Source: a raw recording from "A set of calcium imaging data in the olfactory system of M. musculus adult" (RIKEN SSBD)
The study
In vivo two-photon GCaMP imaging of the adult mouse olfactory system (sensory neuron cell bodies, their axon terminals in glomeruli, mitral/tufted cells), comparing activity during nasal airflow and during odors.

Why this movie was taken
It is one trial of a series on mechanosensory (airflow) responses, not selected for what it shows. It films olfactory sensory neuron cell bodies in the olfactory epithelium of a living mouse; the GCaMP variant is not recorded. The site and an unnamed odor are inferred from the folder name "OE_odor". Artificial sniffing is inferred at one cycle per 0.6 s. Stimulus times are not recorded; odor onset near 49 s is an inference from signal timing in sampled trials of the series. Both panels show the same 509 x 24 µm strip, 0.66 µm per pixel, enlarged 3x. Top: fluorescence (gray, lightly smoothed). Bottom: dF/F against the 42-47 s mean (3 µm blur): black no change; red, yellow, white increasing; blue, cyan decreasing. There are 282 frames, 0.106 s apart, each the mean of 3 scans, covering 30.0-59.8 s of a 60 s recording. No motion or bleaching correction; airflow may move the tissue.

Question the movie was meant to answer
Does fluorescence in individual cell bodies change during artificial sniffing or around the presumed odor period, and if so, in which cells and when?

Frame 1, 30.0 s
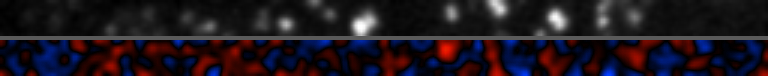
The olfactory sensory neurons appear to be near their resting calcium level, with no coordinated response across the strip. About a dozen rounded cell bodies stand out, a few much brighter than the rest. That spread could reflect GCaMP expression, resting calcium or depth, so brightness alone does not identify active cells. Relative to the later 42-47 s reference, the epithelium shows a weak patchwork of rises and falls that mostly ignores cell outlines, as expected from noise in dim tissue. One moderately bright soma right of centre coincides with a stronger positive patch, so its calcium may be slightly higher now, but a single frame cannot establish an event.

From other work, each mature neuron typically expresses one odorant receptor and extends cilia into the nasal mucus. Receptor activation raises cAMP, opens cyclic-nucleotide-gated channels and, with chloride efflux, depolarizes the cell; spiking then admits calcium into the soma, where GCaMP reports it. Some of these neurons also respond to airflow pressure, apparently through the same cascade.

The trial therefore asks whether individual somata follow the inferred 0.6 s sniff cycle, and which respond around the presumed odor onset near 49 s. Neighbours carrying different receptors should respond differently, whereas tissue movement would shift many together.

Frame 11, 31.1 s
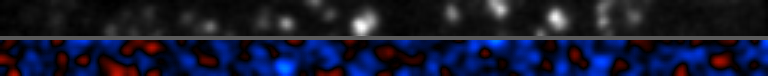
The sensory neurons remain near baseline, and no soma shows a clear calcium transient over these 1.1 s, although the interval should span nearly two inferred sniff cycles. The moderately bright soma right of centre loses its positive patch by 30.3 s, regains it at 30.6–30.8 s and loses it again by 31.1 s. Much of the strip wavers with it, slightly low at 30.3–30.4 s and lower at 31.0–31.1 s, so the earlier hint of raised calcium in that one cell is not supported.

At 31.1 s most of the strip reads below reference, including the dim tissue between somata. Neurons carrying different receptors would not be expected to lose calcium together with that background, so a slight focus shift from tissue movement, or a fluctuation in excitation or detection, is more likely than inhibition.

One soma left of centre overlaps a negative patch in most of these frames, so its calcium may be a little lower now than at 42–47 s, though a small displacement could produce the same difference.

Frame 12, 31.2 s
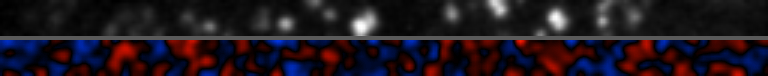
The sensory neurons remain near resting calcium, and no soma produces a distinct transient. What changes is the shared background: the slight strip-wide deficit at 31.1 s gives way within 0.1 s to a near-even mix of weak rises and falls, in dim tissue as well as over cell bodies. Neurons carrying different receptors have no obvious reason to regain calcium in unison within a single frame, and the somata keep their positions and relative brightness. This strengthens the reading of the dip as a brief focus shift or a fluctuation in excitation or detection. One reversal cannot tie it to airflow.

The soma left of centre still overlaps a negative patch, but a weaker one. Part of its earlier deficit was therefore probably the shared dip, and any lower calcium of its own remains unproven. Positive patches near the brighter somata right of centre spread past the cell outlines, so they do not identify responding neurons.

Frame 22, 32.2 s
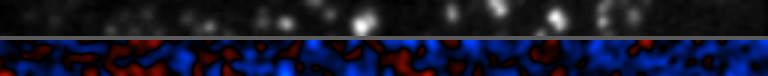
The sensory neurons still show no distinct transient, but a small offset now persists around one bright, elongated soma (possibly two touching cells) right of centre. A positive patch covers it from 31.2 to 32.0 s, outlasting the flicker elsewhere, while the neighbouring column of small somata stays mostly below reference. The patch does not build and decay like a calcium event, and it spills beyond the cell. Slightly higher resting calcium than at 42–47 s is possible, but a small positional difference could also produce such adjacent rises and falls.

At 32.2 s the strip-wide deficit returns, strongest toward the right, in cells and dim tissue alike, and nearly erases the patch. This again suggests focus or detection rather than inhibition. A milder dip at 31.6–31.7 s falls between, so with those near 30.4 and 31.1 s there are now four dips about 0.6 s apart, the inferred sniff cycle. Airflow-driven tissue movement is therefore plausible, though four uneven dips are a short record of a rhythm.

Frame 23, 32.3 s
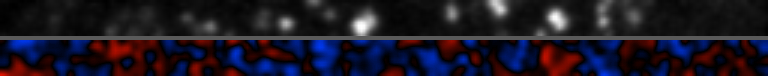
The sensory neurons stay near resting calcium, and the strip-wide deficit of 32.2 s lifts within one frame, most clearly toward the right, where weak rises and falls mix again in cells and dim tissue alike. Like the recovery after 31.1 s, this points to focus or detection rather than neurons regaining calcium together.

As the dip lifts, the positive patch returns over the bright, elongated soma right of centre, while the neighbouring column of small somata still reads below reference. GCaMP signals usually take hundreds of milliseconds to decay, so a loss and return this quick suggests that the dip briefly masked a steady offset, not that the cell fired anew. That offset could be slightly higher resting calcium or a small displacement relative to 42-47 s; the adjacent negative patch keeps displacement plausible. The brightest soma, near the middle, shows no rise. The strongest local change lies in dim tissue at the far left, without a resolved soma, and is probably noise.

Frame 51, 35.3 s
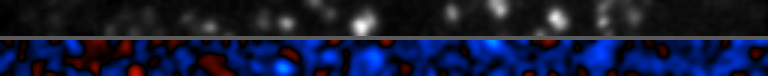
The sensory neurons show no clear odor- or airflow-like calcium transient over these 3 s; instead the whole strip keeps dimming and recovering about once per inferred sniff. Shared dips come near 32.8, 33.5, 34.0, 34.6 and 35.3 s, in somata and dim tissue alike. A recurring loss common to neurons that should carry different receptors fits airflow moving the epithelium better than calcium falling in all of them together.

The bright, elongated soma right of centre keeps its small positive offset between dips and loses it during most of them, so its flicker largely follows this cycle. The neighbouring column of small somata loses most of its deficit from 33.6 s, so the two do not always change in opposition. This weakens simple sideways displacement as the explanation, leaving slightly higher resting calcium or a focus difference possible.

The dip at 35.3 s is the deepest so far: somata lose roughly 6–17%, with large losses along one lobe of the brightest cell and over the small column, and the elongated cell's offset is erased. Dim tissue falls too, so inhibition of particular neurons does not explain it.

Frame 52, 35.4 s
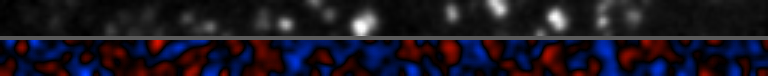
The sensory neurons stay near resting calcium, and the dip of 35.3 s lifts within one frame: cell bodies and dim tissue together return to a mix of weak rises and falls. Neurons carrying different receptors are unlikely to regain calcium in unison, and GCaMP seldom changes across a whole field that fast, so tissue movement or a fluctuation in excitation or detection remains more likely than release from inhibition.

The bright, elongated soma right of centre shows its small positive offset again, while the neighbouring column of small somata still reads slightly low, so the dip probably only masked that offset. The brightest cell's main lobe returns to reference, but its other lobe keeps part of a deficit that was also deepest there during the dip. Such an uneven loss suggests slight sideways movement or tilt as well as a change of focus. The quick recovery continues the roughly 0.6 s sequence of dips, as expected if each sniff displaces the tissue.

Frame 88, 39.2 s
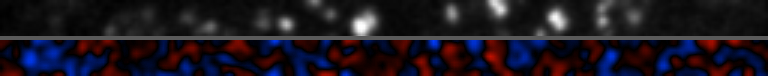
The sensory neurons stay near resting calcium through 39.2 s, and no soma makes a distinct rise and decay. The shared dips continue through these 4 s, near 35.8, 36.4, 37.0, 37.6, 38.2 and 38.9 s, with recoveries between, so the inferred sniff cycle keeps moving the fluorescence of cells and dim tissue together.

The brightest cell, near the middle, follows this cycle weakly: its main lobe reads slightly above reference between dips, as at 36.7 and 37.8 s, and slightly below during them. The bright, elongated soma right of centre does the same more strongly, about 6–9% high at 36.7 and 37.8 s and 5–8% low at 36.3, 38.2 and 38.9 s. Neither cell therefore holds a steady state that would indicate a calcium change of its own.

Beneath the cycle, the elongated soma's average offset shrinks compared with 32–34 s, which could be slow calcium drift or a small positional change. The small-soma column remains mostly low and sinks further in each dip. The deficit in dim tissue at the far left has no resolved soma and is probably noise.

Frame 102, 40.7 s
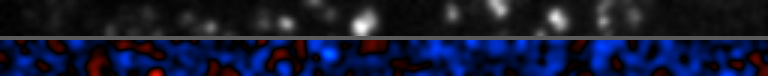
The sensory neurons still show no distinct calcium transient, while the shared dip goes on recurring at the inferred sniff rate. The right half of the strip falls below reference at 39.4, 40.0 and 40.7 s, in somata and dim tissue alike, and largely recovers between dips. This continues the sequence of roughly 0.6 s dips seen since the start and strengthens the case for airflow-driven tissue movement.

The dip is uneven: the left is less affected, and the brightest cell loses only a few percent, mostly from its smaller lobe, while the tissue along its upper flank reads slightly high at 40.7 s. This weakens a uniform excitation or detection drop and favours local tilt or displacement. Falls and recoveries within 0.2–0.3 s across unrelated neurons also fit synchronized calcium changes poorly.

The elongated soma right of centre swings with the cycle, near or slightly above reference between dips, as at 40.2 s, and up to 9% low by 40.7 s. The neighbouring small-soma column is low in every dip and almost recovers between them, so neither cell shows a change separable from the shared movement.

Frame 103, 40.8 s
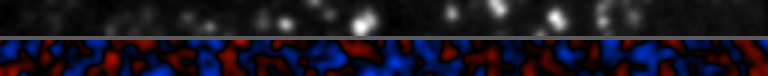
The sensory neurons remain near resting calcium, and the dip of 40.7 s largely lifts within one frame: the right half returns to a mix of weak rises and falls in somata and dim tissue. The recovery is faster than most GCaMP signals decay and shared by presumably unrelated neurons, so it still fits tissue returning toward its reference position better than synchronized calcium entry.

The small-soma column stays below reference, though less deeply. The new positive patch beside it lies mainly in dim tissue along its flank rather than over the cell bodies, so it does not identify a responding neuron. The brightest cell still reads slightly high along one flank, with a deficit close by, as a small displacement could produce. The elongated soma right of centre does not clearly regain its positive offset with this recovery, which weakens the idea that dips merely mask a steady calcium difference.

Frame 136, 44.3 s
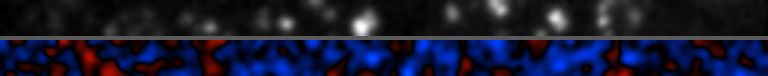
The olfactory sensory neurons remain near resting calcium, and none makes a distinct rise and decay. The shared dip returns about every 0.6 s, near 41.1, 41.9, 42.4, 43.0, 43.5 and 44.3 s. It is deepest at 44.3 s, through the middle and right, in somata and dim tissue alike; several right-hand cell bodies also look fainter, while parts of the left read slightly high.

A steady 0.60 s rhythm has now run since 30 s. In two other trials of this field the dips fall at the same times after the recording starts, which breathing or pulse would not be expected to do. The rhythm is therefore most likely set by the artificial sniff, assuming the sniffer shares the recording's clock. The cells shift sideways by only a fraction of a micrometre, so much of the dimming probably comes from movement in depth. The right lobe of the brightest cell falls strongly in the dip while its main lobe barely changes, as uneven movement would produce.

The elongated soma shows no sustained offset. From 42 s the tissue is compared with a mean that includes these frames, so a slow calcium difference would naturally look smaller.

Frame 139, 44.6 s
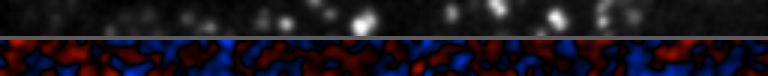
The olfactory sensory neurons stay near resting calcium while the dip of 44.3 s lifts within one frame. By 44.4 s several right-hand somata, including the elongated one, brighten again, and dim tissue recovers with them. As in earlier cycles, this fits tissue returning to position better than calcium entering many presumably unrelated neurons together.

The left adds evidence for movement: a small soma there that read about 8% high during the dip dims as the others recover, and it has run opposite to the rest through many earlier cycles. Opposite changes would be expected if the epithelium tilts or shifts, carrying some cells into focus and others out; a uniform change in excitation or detection would not produce them. The sniff-like period makes airflow the likely cause, though the airflow itself was not recorded.

Much of the strip reads slightly high at 44.4–44.5 s, then settles to a weak mix by 44.6 s. No soma continues to rise, so this is not a response. The reference average includes dips, so frames between them should read slightly high.

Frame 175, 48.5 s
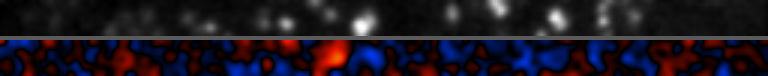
One olfactory sensory neuron may be starting to raise its calcium: at 48.5 s a local increase appears over a dim soma just left of the brightest cell, stronger than this cell has shown before. The soma looks slightly brighter, whereas from 44.6 to 48.4 s it only rose and fell with the shared cycle. Most other neurons stay within the usual weak mix, so this is not a strip-wide recovery from a dip. In fact the rise comes in the low part of the cycle, when this soma has usually dimmed with its neighbours, so movement should have lowered its signal.

If real, the rise could be spontaneous spiking, an airflow response or the first odor response. It precedes the presumed 49 s onset, but that time is itself inferred.

The evidence is one frame. The patch peaks near the soma's flank and spreads into dim tissue, while the brightest cell's right lobe falls, so local displacement could contribute. A calcium transient should persist over this soma and decay over hundreds of milliseconds or longer.

The shared dips go on about every 0.6 s to 48.5 s. At 47.0 s one noisier frame scatters strong patches through dim tissue, but they vanish by the next frame and mark no cell.

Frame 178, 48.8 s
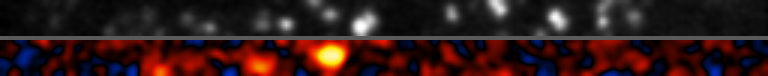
The olfactory sensory neuron just left of the brightest cell is now raising its calcium: its GCaMP signal climbs in every frame from 48.5 to 48.8 s, and the increase settles squarely over its soma, which brightens visibly. This removes most of the earlier doubt about a flank artefact. The brightest cell beside it stays near reference, so displacement or a detection change explains the rise poorly.

Two more dim neurons begin to follow together: a second soma farther left, and a faint one farther left still at the strip's edge. Both are clearly elevated by 48.8 s, about 0.3 s behind the first, while the brighter cell next to the second soma barely changes. Much of the strip reads slightly high too, probably the usual shared shift, but far more weakly.

Selective, staggered rises fit neurons with different receptors beginning an odor response, probably by spike-driven calcium entry. In two other trials of this field the same cell starts within about 0.1 s of the same time, so spontaneous firing is unlikely and a timed stimulus is the better explanation. The stimulus log is missing, so a change in airflow remains possible. No decay is visible yet.

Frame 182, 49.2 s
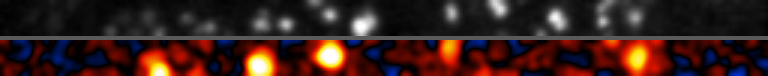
At least four olfactory sensory neurons are now raising their calcium, while most others stay near reference. The first responder, left of the brightest cell, stays high; the second climbs to a similar level, and the faint spot at the strip's edge proves to be a real riser over a dim soma. A dim soma beyond the small-soma column joins from about 48.9 s and brightens visibly by 49.2 s. A cell right of the brightest one may be a fifth, but its increase is weaker and off-centre.

The shared dip at 49.0–49.1 s makes a useful control: it lowers much of the right half, yet the far-right soma keeps rising through it, so movement explains the rise poorly. Recovery from that dip probably exaggerates the final step at 49.2 s.

This strengthens the odor reading. Differences in receptor sensitivity or odor arrival through mucus could produce the roughly 0.4 s stagger, though airflow-evoked activity is not excluded. No decay is visible yet.

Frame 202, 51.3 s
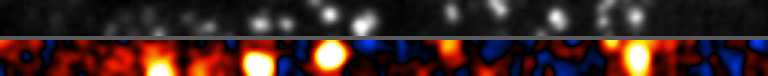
The responding olfactory sensory neurons build to high calcium over more than two seconds, spanning over three inferred sniffs. The dF/F display saturates, but the fluorescence shows the course: the second responder and the edge soma level off near 51 s, as does the far-right soma, while the first responder is still climbing at 51.3 s. Small steps in these rises follow the shared 0.6 s dips, so they need not be calcium arriving sniff by sniff.

The weaker signal right of the brightest cell rises abruptly at 49.2 s and persists, so it is probably real, though its off-centre position could mean a neighbour just outside the strip. Another increase has grown since about 49 s between the edge soma and the second responder, peaking near 50.6 s, over dim tissue beside a visible soma. The signal at the top of the small-soma column climbs more slowly and steadily, without the early rush of the main responders, perhaps in a cell cut by the strip's edge.

The brightest and elongated cells stay near reference, supporting selective activation. Continued odor-driven spiking, smoothed by GCaMP's slow decay, probably sustains these signals; prolonged airflow responses remain possible.

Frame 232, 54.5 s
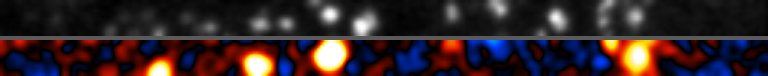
The responding olfactory sensory neurons still hold high calcium about six seconds after the first rise, but their time courses now part. The first responder rises a little further to a plateau. The second responder and the edge soma peak near 51–52 s and by 54.5 s have lost roughly a fifth to a quarter of their rise, and the far-right soma about a seventh. The signal between the edge soma and the second responder falls more but stays above reference.

The signal at the top of the small-soma column keeps climbing and nears a plateau, so it is a real, slow response, perhaps from a cell cut by the strip's edge. A dim cell on the far side of the edge soma also rises slowly, highest near 52–53 s, and then weakens. The weak signal right of the brightest cell declines gradually.

The shared dip at 54.5 s adds a brief drop, but the decline runs through many cycles, and unresponsive cells keep their brightness, so bleaching does not explain it. Falling odor drive or adaptation could both lower spiking; in other mouse work, weaker glomerular responses after a long odor were traced to adaptation in the sensory neurons (PMC4585128). Odor offset is not recorded here. The brightest and elongated cells remain near reference.

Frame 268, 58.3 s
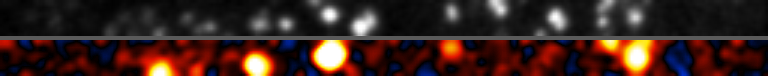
The responding olfactory sensory neurons still hold raised calcium nearly ten seconds after the first rise, but most continue to wane, each at its own pace. By 58.3 s the second responder has lost more than half of its peak rise, the edge soma about 40% and the far-right soma about 30%. The first responder has slipped only slightly below its plateau, although it stays above the dF/F display limit. The slow signal at the top of the small-soma column peaks near 55 s and declines gently.

The weak signal right of the brightest cell falls to about a third of its peak, dimming and returning with the shared 0.6 s dips as it does so. The weak increases flanking the edge soma also flicker with the dips but stay above reference on average.

Continued spiking is probably needed, since GCaMP decay alone rarely spans such a course. Lingering odor could drive it while adaptation weakens it, but offset is unrecorded. Different rates of decline would be expected if receptors differ in sensitivity or neurons adapt differently. The brightest and elongated cells stay near reference, so the activity remains selective.

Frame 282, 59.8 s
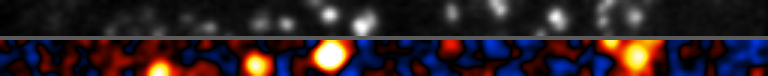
The responding olfactory sensory neurons keep calcium raised to the end of the movie, about eleven seconds after the first rise, so no return to baseline is seen. The first responder remains above the display limit and has lost only about a tenth to a fifth of its rise. The second is down to about 40% of its peak, the edge soma and the far-right soma to about 60%. The weak signal right of the brightest cell is down to a third, while the slow one at the top of the small-soma column keeps about four fifths. Fading odor drive or adaptation could reduce spiking, but odor offset is unrecorded.

Shared deficits return near 58.5, 59.1–59.3 and 59.7–59.8 s, with recoveries between. This sniff-paced rhythm continues during the response, so the responders' quick fluctuation is probably tissue movement, and the final dip exaggerates their decline.

Overall, at least four neurons responded selectively near the presumed odor onset, while the brightest and elongated cells stayed near reference. In the second and far-right responders the sniff-paced fluctuation stays in step with unresponsive cells and about as large, relative to brightness, as before the response. No sniff-locked calcium signal could therefore be separated from movement.

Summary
Olfactory sensory neurons detect odorants on cilia in the nasal mucus. In other work, receptor-driven cAMP opens ion channels, the cell depolarizes, and spiking admits calcium that GCaMP reports in the soma; airflow pressure can engage the same cascade.

From 30 to 48 s, the neurons here stayed near resting calcium. Strip-wide dips recurred every 0.60 s, in somata and dim tissue together, and could lift within one frame (35.3–35.4, 40.7–40.8 s), while a few cells changed in the opposite sense. Tissue movement paced by the artificial sniff probably caused them: two other trials of this field show the same rhythm at the same times, unlike breathing or pulse.

At 48.5 s a dim soma left of the brightest cell began to raise its calcium. A second soma farther left and one at the strip's edge followed by 48.8 s, and a far-right soma near 49.0 s. The last three peaked near 51–52 s and by 59.8 s had fallen to about 40–60% of their peaks; the first stayed close to its plateau. Weaker signals arose right of the brightest cell, beside the edge soma and, more slowly, atop the small-soma column. The brightest and elongated cells stayed near reference, so activation was selective.

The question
The movie answers partly. Around the presumed odor period the answer is yes: at least four individual somata rose from 48.5–49.0 s, clearly by 49.2 s, and remained raised at 59.8 s, while most neighbours did not follow. The weaker signals right of the brightest cell and atop the small-soma column are probable further responders. The same four somata respond at nearly the same times in two other trials, so spontaneous firing is unlikely and a timed stimulus, probably the odor, is the cause. A change in airflow is not excluded without stimulus times.

For artificial sniffing, fluorescence clearly changes every cycle, but no soma has a sniff-locked calcium signal separable from movement. Most cells dip in phase with dim tissue, and what remains after removing the shared dip is within noise or no larger than about 2% of a cell's brightness. A calcium change in step with the movement would stay hidden.

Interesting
1. Raised calcium lasted about eleven seconds, through many sniffs, but waned in most responders while unresponsive cells kept their brightness. Odor lingering in mucus could sustain spiking, and adaptation could weaken it. The persistence and waning are clear, their causes unknown. Recording past odor offset, with measured odor concentration and varied pulse lengths, would test this.

2. Responders differed in time course: onsets spread over about 0.5 s, the second lost more than half its rise while the first lost little, and the signal atop the small-soma column peaked only near 55 s. In other in vivo work, latency and waveform also vary between these neurons (PMC9354957). Receptor sensitivity or local odor access could differ. I am fairly confident of the differences, since two other trials repeat them, but not of the cause. Motion-corrected traces across concentrations, with receptor identification, could separate these.

3. The main responders were dim beforehand, while the brightest cell stayed unresponsive in all three trials examined. Bright cells may express other receptors, or have high resting calcium or poor health. This is tentative: few cells are seen, dF/F favours dim ones, and the bright elongated soma, silent here, rises by about a quarter in another trial. An odor panel, forskolin and a calcium-independent reference fluorophore would help.

